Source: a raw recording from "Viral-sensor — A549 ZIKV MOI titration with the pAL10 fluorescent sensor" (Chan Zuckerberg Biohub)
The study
Live A549 human lung adenocarcinoma cells carrying a fluorescent Zika-virus sensor were filmed on a Dragonfly confocal, in an uninfected control well and in wells given Zika virus at MOI 0.2, 1 or 5 (16 fields each).

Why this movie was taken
It is one field of the MOI 5 well (04), part of a viral-sensor timelapse effort; nobody chose it for what it shows. Left: pAL10 fluorescence (GFP readout), white. Right: label-free phase of the same field, one plane. From general knowledge, not the record, flavivirus sensors of this kind are anchored in the endoplasmic reticulum and move into the nucleus once the viral protease cuts them. There are 100 frames, 30 min apart, 0 to 49.5 h after the first frame; time since infection is not recorded. Scale 0.412 µm per pixel. Fluorescence is a projection that may not span the cells' whole depth, with gamma 0.7 and fixed contrast; the brightest parts can saturate. Bleaching, drift and focus are uncorrected. Fields of one well may overlap.

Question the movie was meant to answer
Do the sensor's brightness and location, and the cells' shape and number, change over time at MOI 5, and if so when and in which cells?

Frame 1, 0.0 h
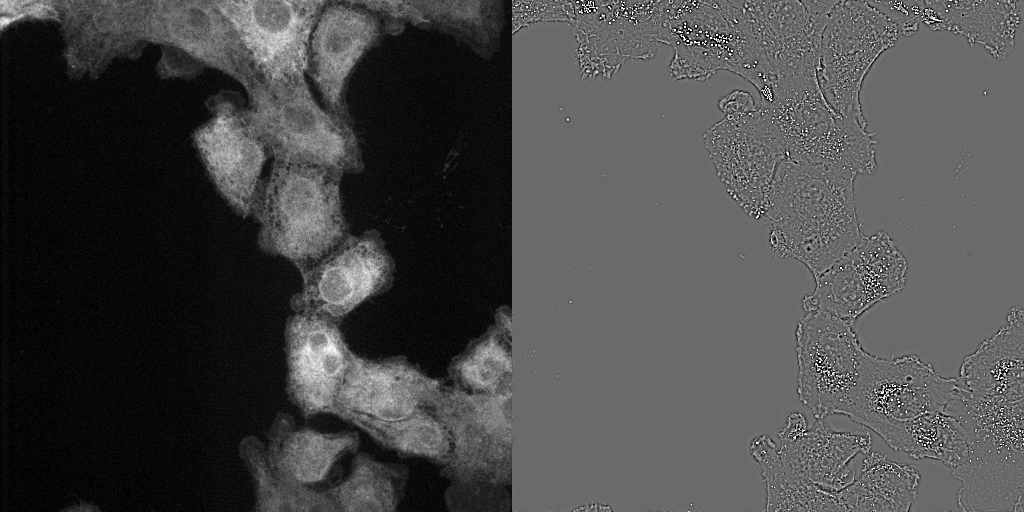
These A549 cells, a lung epithelial cancer line, carry a sensor that probably sits in the endoplasmic reticulum (ER), where Zika translates its polyprotein and builds replication compartments. In sensors of this kind, the viral NS2B-NS3 protease, which works at the ER membrane, cuts the tether and frees the fluorescent part to enter the nucleus [PMC9640912]. Nuclear signal would therefore report protease activity inside a cell, rather than viral entry. The experiment asks when each cell makes that switch at MOI 5, a dose at which most cells should meet virus, and whether its shape and survival then change.

At this first time point the sensor looks largely uncut. It fills a fine cytoplasmic mesh that thins toward the cell edges and outlines several nuclei as bright rims, as expected for ER continuous with the nuclear envelope, and those nuclei are dimmer inside than the surrounding cytoplasm. Other nuclei are harder to judge, probably because ER above and below them adds to the projection. Expression varies between neighbours, and one cell shows two small nuclear outlines, either two nuclei or one folded nucleus. The cells are spread, joined in strips beside open substrate, with ruffled margins and granules clustered near many nuclei. None is rounded or obviously dying, though early infection cannot be excluded.

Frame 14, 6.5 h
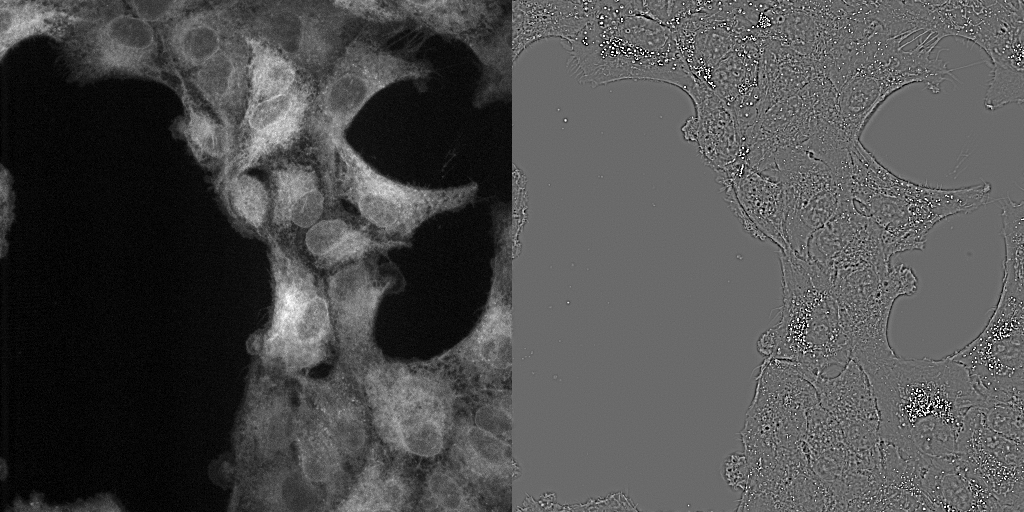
Much of this neighbourhood is dividing, so these cells are still cycling and show no clear sign of viral protease activity. The bright cell in the upper group rounds up by 4.5 h, held by fine retraction fibres as it lets go of the substrate. Its nuclear outline is gone, as expected when the envelope breaks down and merges into mitotic ER. A neighbour is also rounded. By 5.5 h the bright cell and two cells in the strip below have been replaced by pairs of compact daughters, which respread by 6.5 h with sensor again rimming their nuclei. Close timing may be chance or partial synchrony after plating.

Young daughters' nuclei look nearly as bright as their cytoplasm, probably because ER lies over and under them in compact cells; some trapping or cleavage cannot be excluded. Spread neighbours keep dim nuclei. The cell with a double nuclear outline at 0 h shows one oval nucleus from 0.5 h, so it held a single folded or lobed nucleus.

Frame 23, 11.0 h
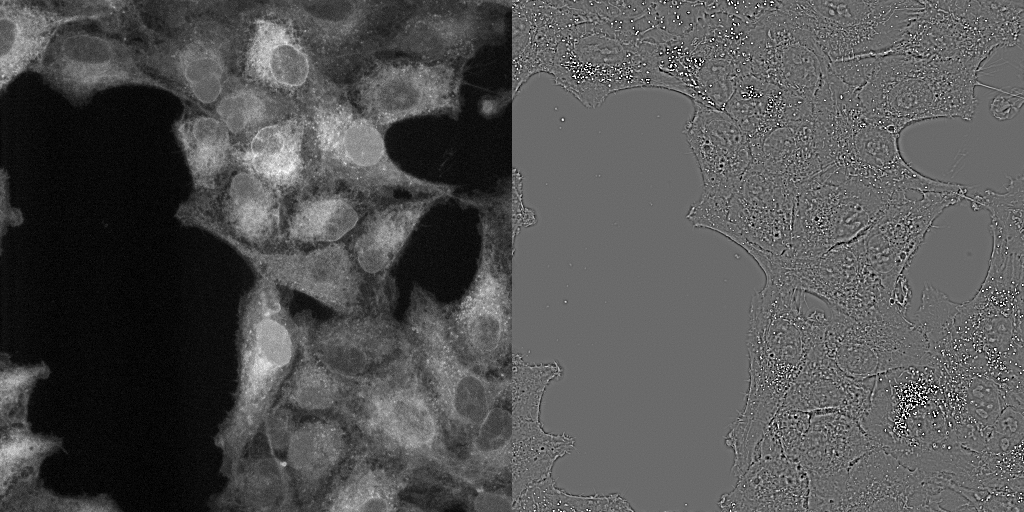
Viral protease has probably become active in two cells, the first convincing switch in this field. One borders the upper gap on the far side of the strip; the other lies along the strip's free edge. Both have dimmer nuclei at 8 h, which draw level with the cytoplasm around 9.5-10 h and by 11 h are smooth, evenly filled ovals brighter than most of it. Neither cell rounds up or divides as its nucleus fills, so freed reporter entering an intact nucleus fits better than mitotic mixing or overlying ER. Both stay attached, so the signal precedes any visible damage.

Their neighbours still have dim nuclei with bright rims, perhaps because they were infected later or not at all. The bright cell's daughters are among them, which supports overlying ER as the cause of their earlier brightness. Several neighbours pack ER into a dense mass beside an indented nucleus. Flaviviruses can gather ER this way, but respreading after division could too.

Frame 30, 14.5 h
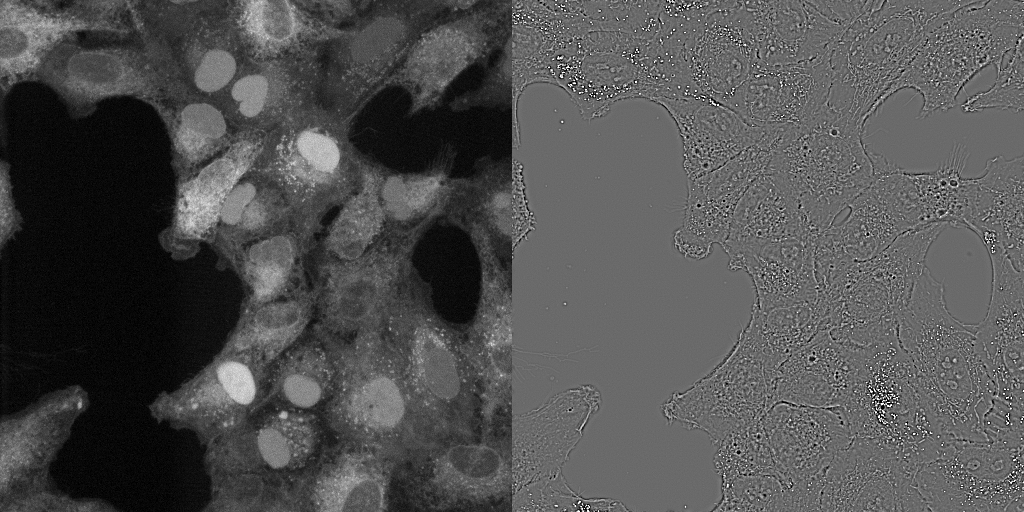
Viral protease activity has now spread through much of this neighbourhood, with about ten cells switched instead of two. Their nuclei fill progressively from about 12 h without rounding or division, while the cytoplasmic ER mesh fades, as expected when tethered sensor is cut and its fluorescent part is imported. The two earliest cells now have the brightest nuclei. Staggered onset could reflect different viral doses, entry times or replication rates.

The remaining cytoplasmic signal is partly punctate in several switched cells; these dots may be sensor in remodelled ER or lysosomes. Several cells that packed ER beside an indented nucleus have now switched, favouring viral ER remodelling over respreading after division.

One central cell still divides between about 12 and 13.5 h, and its daughters keep dim, rimmed nuclei. The bright cell's daughters also look mostly uncut, although strong ER signal could hide early cleavage. Switched cells remain attached, with no clear death yet.

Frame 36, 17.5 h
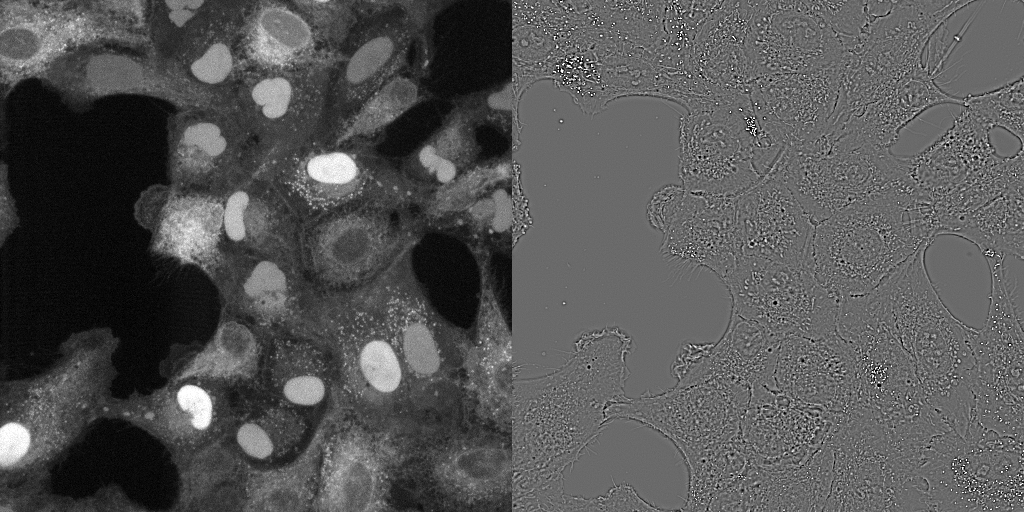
Cells that have already switched keep accumulating freed reporter, and several of their nuclei are now being bent. The two earliest nuclei are near saturation, and a cell in the lower strip brightens steadily over these three hours, consistent with continuing cleavage and import. One cell beside a dense ER mass fills its nucleus by about 15.5 h while the mass dims, apparently a new switch.

That nucleus becomes lobed against the mass, a cell near the right-hand gap has a lobed nucleus from 15 h beside a cluster of small round vacuoles or lipid droplets, and the early free-edge cell's nucleus is notched by 17 h. In other work, Zika gathers ER and cytoskeleton around the nucleus, in part as a tubulin cage [PMC10766649]; pressure from such a mass probably dents these nuclei, although smooth oval nuclei also occur among switched cells.

The free-edge cell still meets a neighbour across the gap by 16 h, so switched cells remain motile. A flat central cell and a small one beside the free-edge cell keep dim, rimmed nuclei. I see no clear death.

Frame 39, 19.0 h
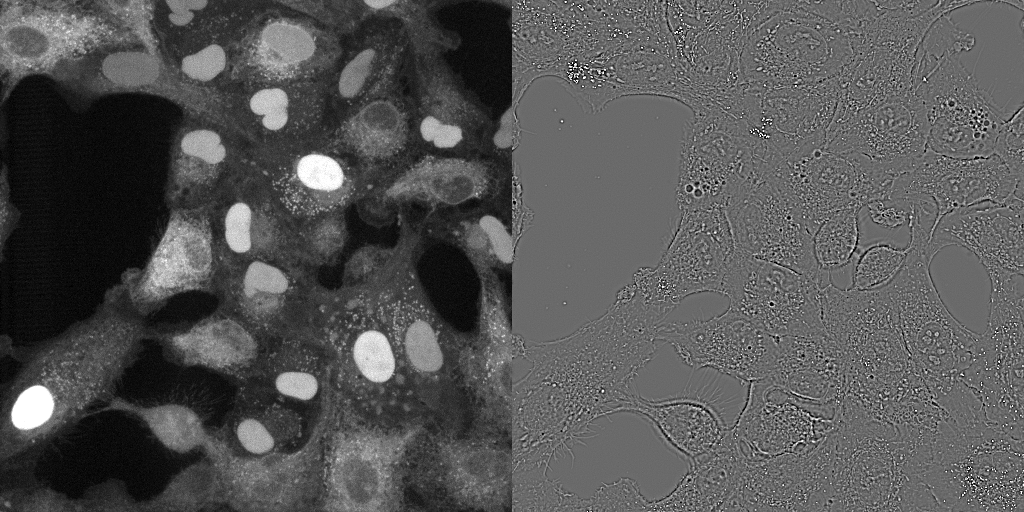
One of the two earliest switched cells, the one on the free edge with the notched nucleus, loses its nuclear barrier. At 18 h its nucleus still holds nearly all the freed reporter. By 18.5 h the nucleus has vanished and the still-spread cell body is evenly brighter, and by 19 h the cell has drawn in, leaving retraction fibres. Mixing before rounding fits envelope breakdown at mitotic entry, but rupture of a virus-stressed nucleus ahead of death looks similar; daughters or fragments would decide. Nuclear signal can thus fall without protease activity falling.

A new switch begins in one daughter of the bright upper-group cell: its nuclear signal rises by about a third between 18 and 19 h while its cytoplasm dims. Its sister beside the large gap stays uncut, so cells born of one division can diverge.

The flat, unswitched central cell has apparently divided: its nuclear outline breaks up by 18.5 h, and two compact cells flank a gap at 19 h.

Round bodies about 2-3 µm across are conspicuous in two switched cells, beside the multilobed nucleus and in the ER mass by the upper gap. They may be ER vacuoles, but uninfected cells of this line carry similar ones, so lipid droplets unrelated to Zika are equally possible. Another strongly switched cell crosses the gap to contact a neighbour, so motility persists.

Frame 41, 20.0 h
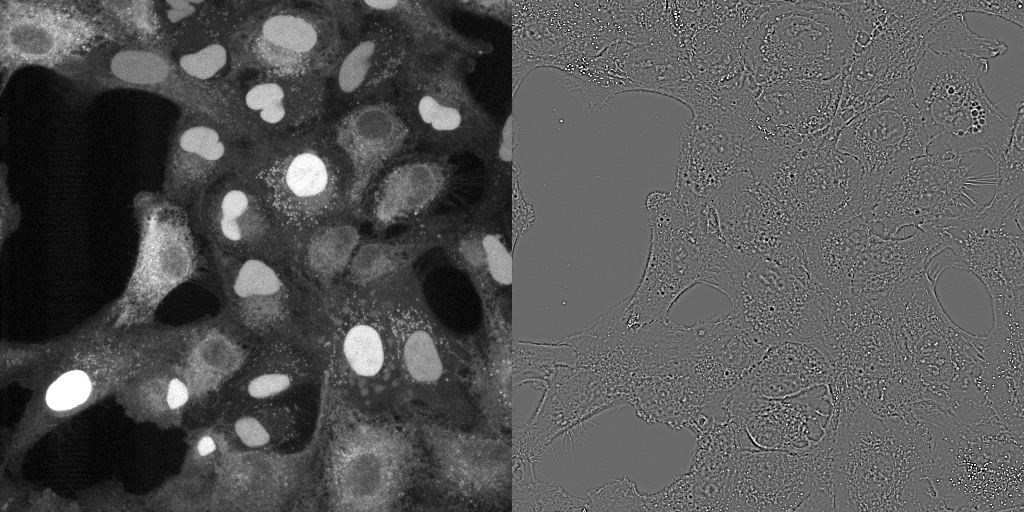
The switched free-edge cell was dividing, not dying, so viral protease activity and some nuclear distortion did not stop it completing mitosis. At 19.5 h two ruffling daughters are spreading apart, with freed reporter still diffuse through their cytoplasm. By 20 h each has a small, bright nucleus and a dimmer cell body. The reporter has therefore been concentrated again within about half an hour, probably by import through pores in the re-formed envelopes, so both daughters inherit cut sensor and the fast rebound need not mean a burst of new cleavage.

The central daughters, by contrast, respread and close the gap between them without bright nuclei, consistent with mostly uncut sensor. The bright cell beside the large gap also keeps a dim, rimmed nucleus as it elongates.

Nuclear deformation advances elsewhere: one switched cell's bean-shaped nucleus becomes nearly bilobed around a perinuclear mass, supporting the ER-cage idea. Vacuoles persist beside the multilobed nucleus; those near the upper gap are less evident, perhaps only out of the phase plane.

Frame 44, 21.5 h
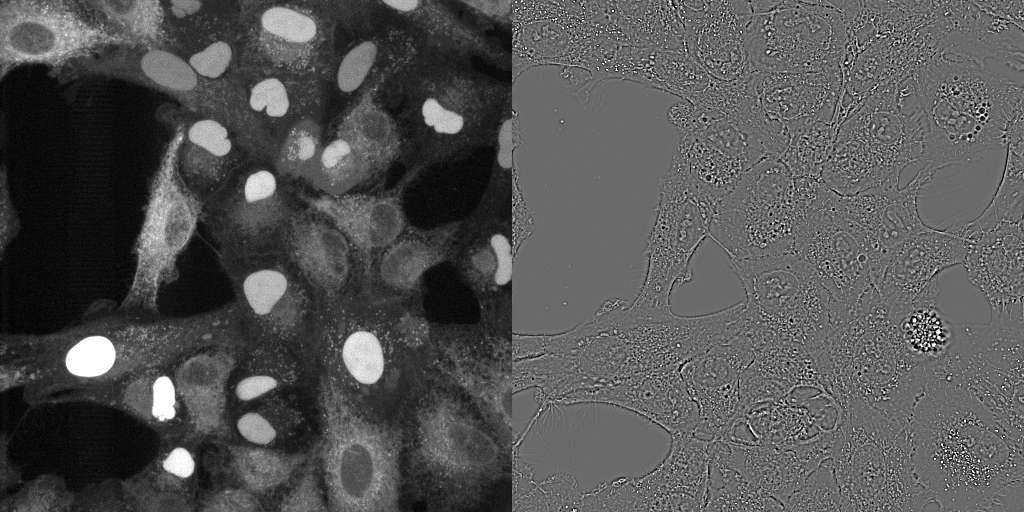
Cell death now appears alongside continued cycling among cells with active viral protease. The first clear death is a moderately switched cell beside a brighter-nucleus neighbour. It retracts by 20.5 h, blebs violently with its nuclear reporter lost by 21 h, and is a compact granular ball at 21.5 h. Blebbing suggests apoptosis and the reporter loss suggests leakage, though rounding could lift it out of the projection. Its brighter neighbour survives, so reporter level alone does not predict death.

The central, very bright cell instead divides: reporter spreads through its rounded body at 20.5 h, two blebbing daughters appear at 21 h, and their nuclei are concentrating reporter again by 21.5 h.

The free-edge daughters' nuclei continue brightening, through import or new cleavage. One is lobed with small buds, perhaps from missegregated chromosomes or incomplete nuclear reassembly. The nearly bilobed nucleus becomes compact, so deformation can reverse. Vacuoles reappear near the upper gap, supporting a focus effect earlier. The elongating bright cell and earlier unswitched central daughters keep dim nuclei.

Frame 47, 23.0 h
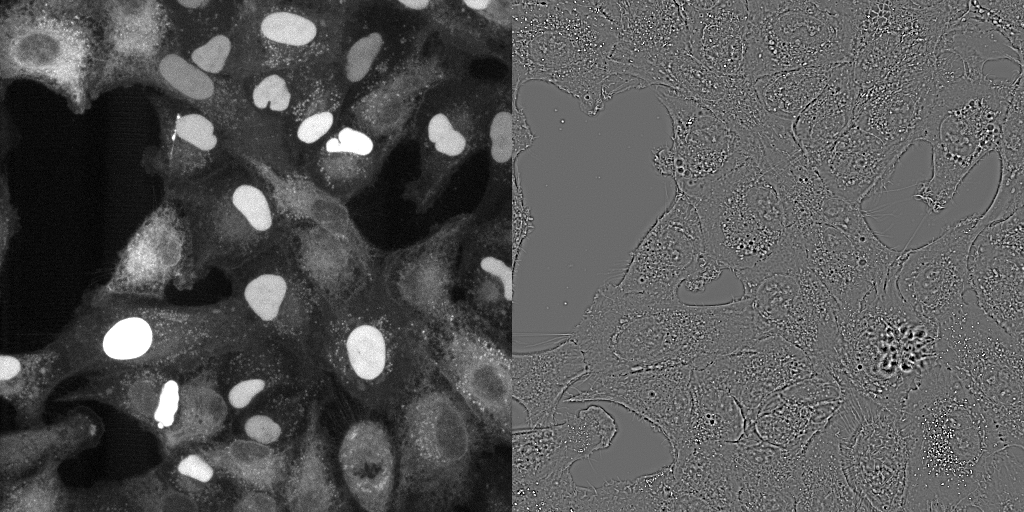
The central cell's daughters refill their nuclei with reporter over about an hour. Both nuclei are still patchy at 21.5 h and near saturation by 22.5-23 h, while the diffuse cytoplasmic signal falls. That shift favours import of inherited, already cut sensor, though new cleavage may add to it. One daughter's nucleus is lobed, with a small bright piece beside it, perhaps a micronucleus. This is a second abnormal nucleus after division in a switched cell, suggestive of missegregation but too few to blame the virus.

The dead cell's granular ball loosens into a cluster of separate bodies, supporting apoptosis.

Cells without clear cleavage stay active. The bright cell beside the large gap retracts its long process into a beaded tether and pushes out a ruffle by 22.5 h, its nucleus still dim and rimmed. A lower-strip cell enters mitosis by 23 h: it becomes a compact oval with an irregular dark patch, probably condensed chromosomes excluding ER. The multilobed, vacuolated cell also extends a protrusion into its gap, so it remains motile.

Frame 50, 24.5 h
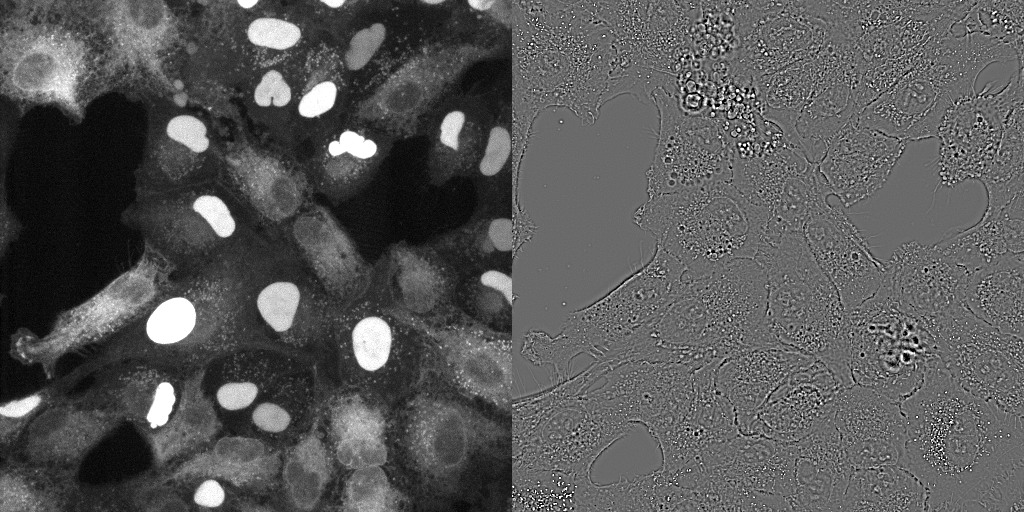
Cell death spreads to two adjoining cells with active viral protease near the upper gap. Both keep smooth, moderately bright nuclei at 23.5 h. One loses its nuclear reporter by 24 h, the other by 24.5 h, leaving faint globules and granular, phase-dense clusters. Fragmentation resembles the earlier apoptotic-looking death, but pore-forming death cannot be excluded. Again brighter cells survive, so accumulated reporter is a poor guide to time of death. Whether the first death triggered its neighbour, or both were simply infected at similar times, is unclear.

The lower-strip mitosis was genuine: two compact daughters appear by 23.5 h and then form dim, rimmed nuclei, consistent with mostly uncut sensor. The bright cell stays uncut too; it extends a ruffling front along the large gap while its rear thins into retraction fibres, so it is migrating.

Among switched survivors, one very bright nucleus becomes a chain of lobes, and the vacuolated cell withdraws its protrusion by 24.5 h, its vacuoles still evident.

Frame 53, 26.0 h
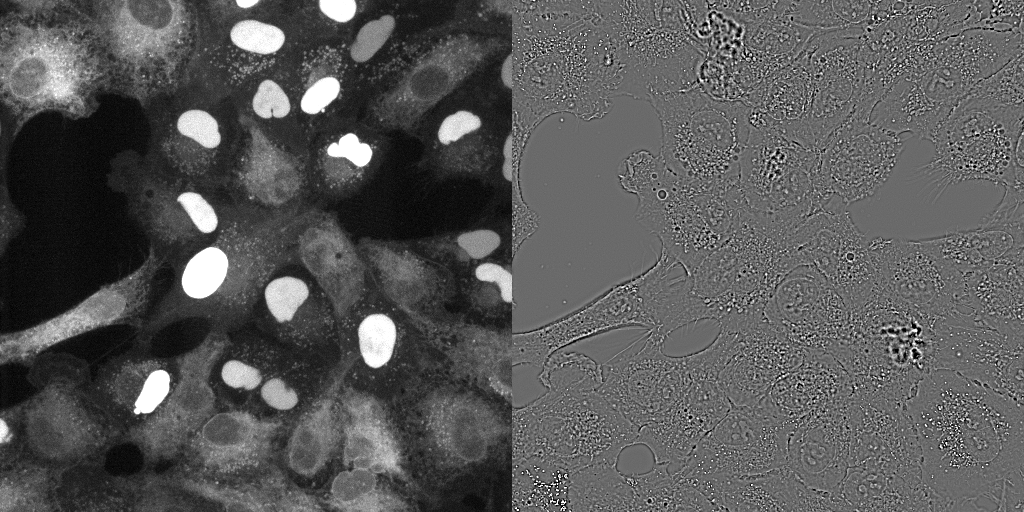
Surviving cells rearrange around the dead ones, and I see no clear new death or protease switch. The apoptotic-looking remains near the upper gap contract into smaller, phase-dense clumps while attached neighbours occupy the vacated space. Whether neighbours are also engulfing debris is not resolved.

Active viral protease still does not prevent movement. A retracted switched cell beside the right-hand gap respreads by 25 h, its narrow nucleus broadening into a bean, probably as tension flattens it. Another pushes a ruffle into the large gap by 26 h. Lower-strip cells shrink the small gap, while the brightest oval-nucleus cell moves away from the strip and a new opening forms between them.

The bright cell stretches along the large gap. Its nucleus is now nearly level with its cytoplasm, but overlying ER in a narrowing cell could explain that, so cleavage remains unproven. Many other lower-strip cells keep dim, rimmed nuclei. Two moderately switched neighbours there develop notched nuclei, consistent with local ER or cytoskeletal pressure.

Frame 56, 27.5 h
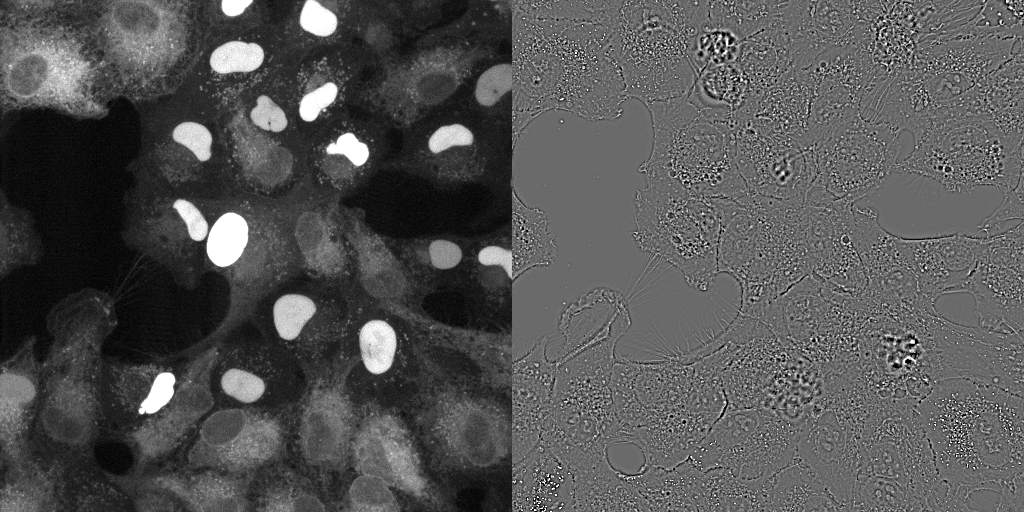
The bright cell, long the best example of uncut sensor, now probably has active viral protease. Its nucleus becomes brighter than its cytoplasm from 26.5 h and is a smooth, filled oval at the edge of the field by 27.5 h. This happens without division and persists after the cell widens, so overlying ER is less likely. The cell keeps migrating: its rear thins to a forked tether by 27 h and lets go by 27.5 h. A dim-nucleus neighbour then ruffles into the vacated gap.

Two more switched cells die. One of the notched-nucleus neighbours loses its nuclear reporter by 26.5 h and becomes a granular cluster; a cell in the upper part of the field follows between 27 and 27.5 h. The first cell's neighbour survives, its notch smoothing out. All five clear deaths have now struck moderately bright nuclei, while the brightest cells persist. Brightness may partly reflect how much sensor a cell made, rather than viral load.

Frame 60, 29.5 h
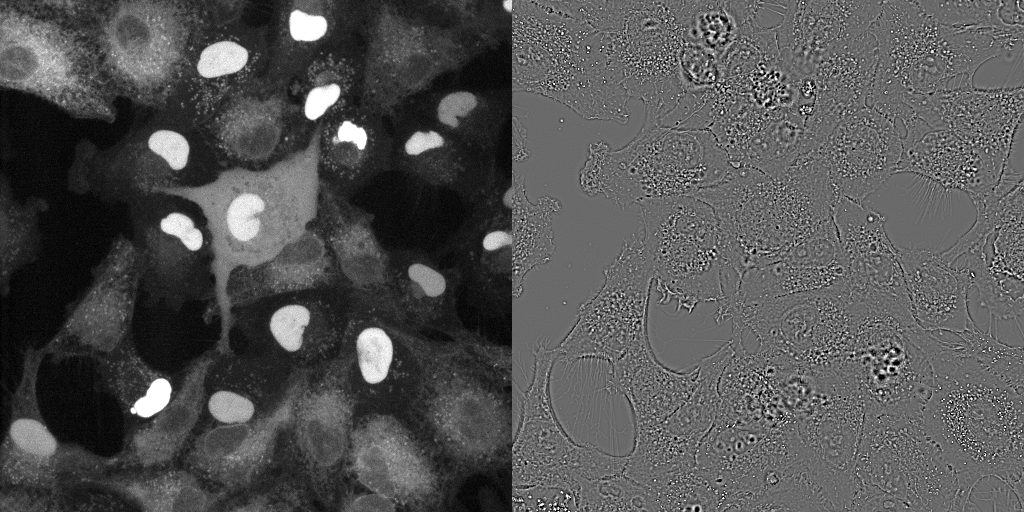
The brightest oval-nucleus cell suddenly releases its freed reporter into the cytoplasm, most likely because it is entering mitosis. At 28.5 h its nucleus is smooth; by 29 h it is slightly notched, and by 29.5 h it is a dimmer C shape in an evenly bright, contracted cell body with drawn-out tails. The two earlier switched dividers also flooded their cell bodies with reporter at envelope breakdown, so this frame probably catches the envelope part-way through opening while an intact plasma membrane keeps the reporter inside. Rupture of a virus-stressed nucleus at its notch is the alternative; rounding and daughters, or fragments, would decide.

A sixth switched cell, beside a dim-nucleus survivor, dies: its notched, moderately bright nucleus breaks into globules by 28.5 h and is gone by 29 h, leaving a granular cluster. Elsewhere, several switched nuclei gain notches or lobes, consistent with continuing perinuclear pressure.

The dim-nucleus migrant extends along the large gap, reaching a neighbour on its far side, while the small lower gap merges with a new opening as cells pull apart.

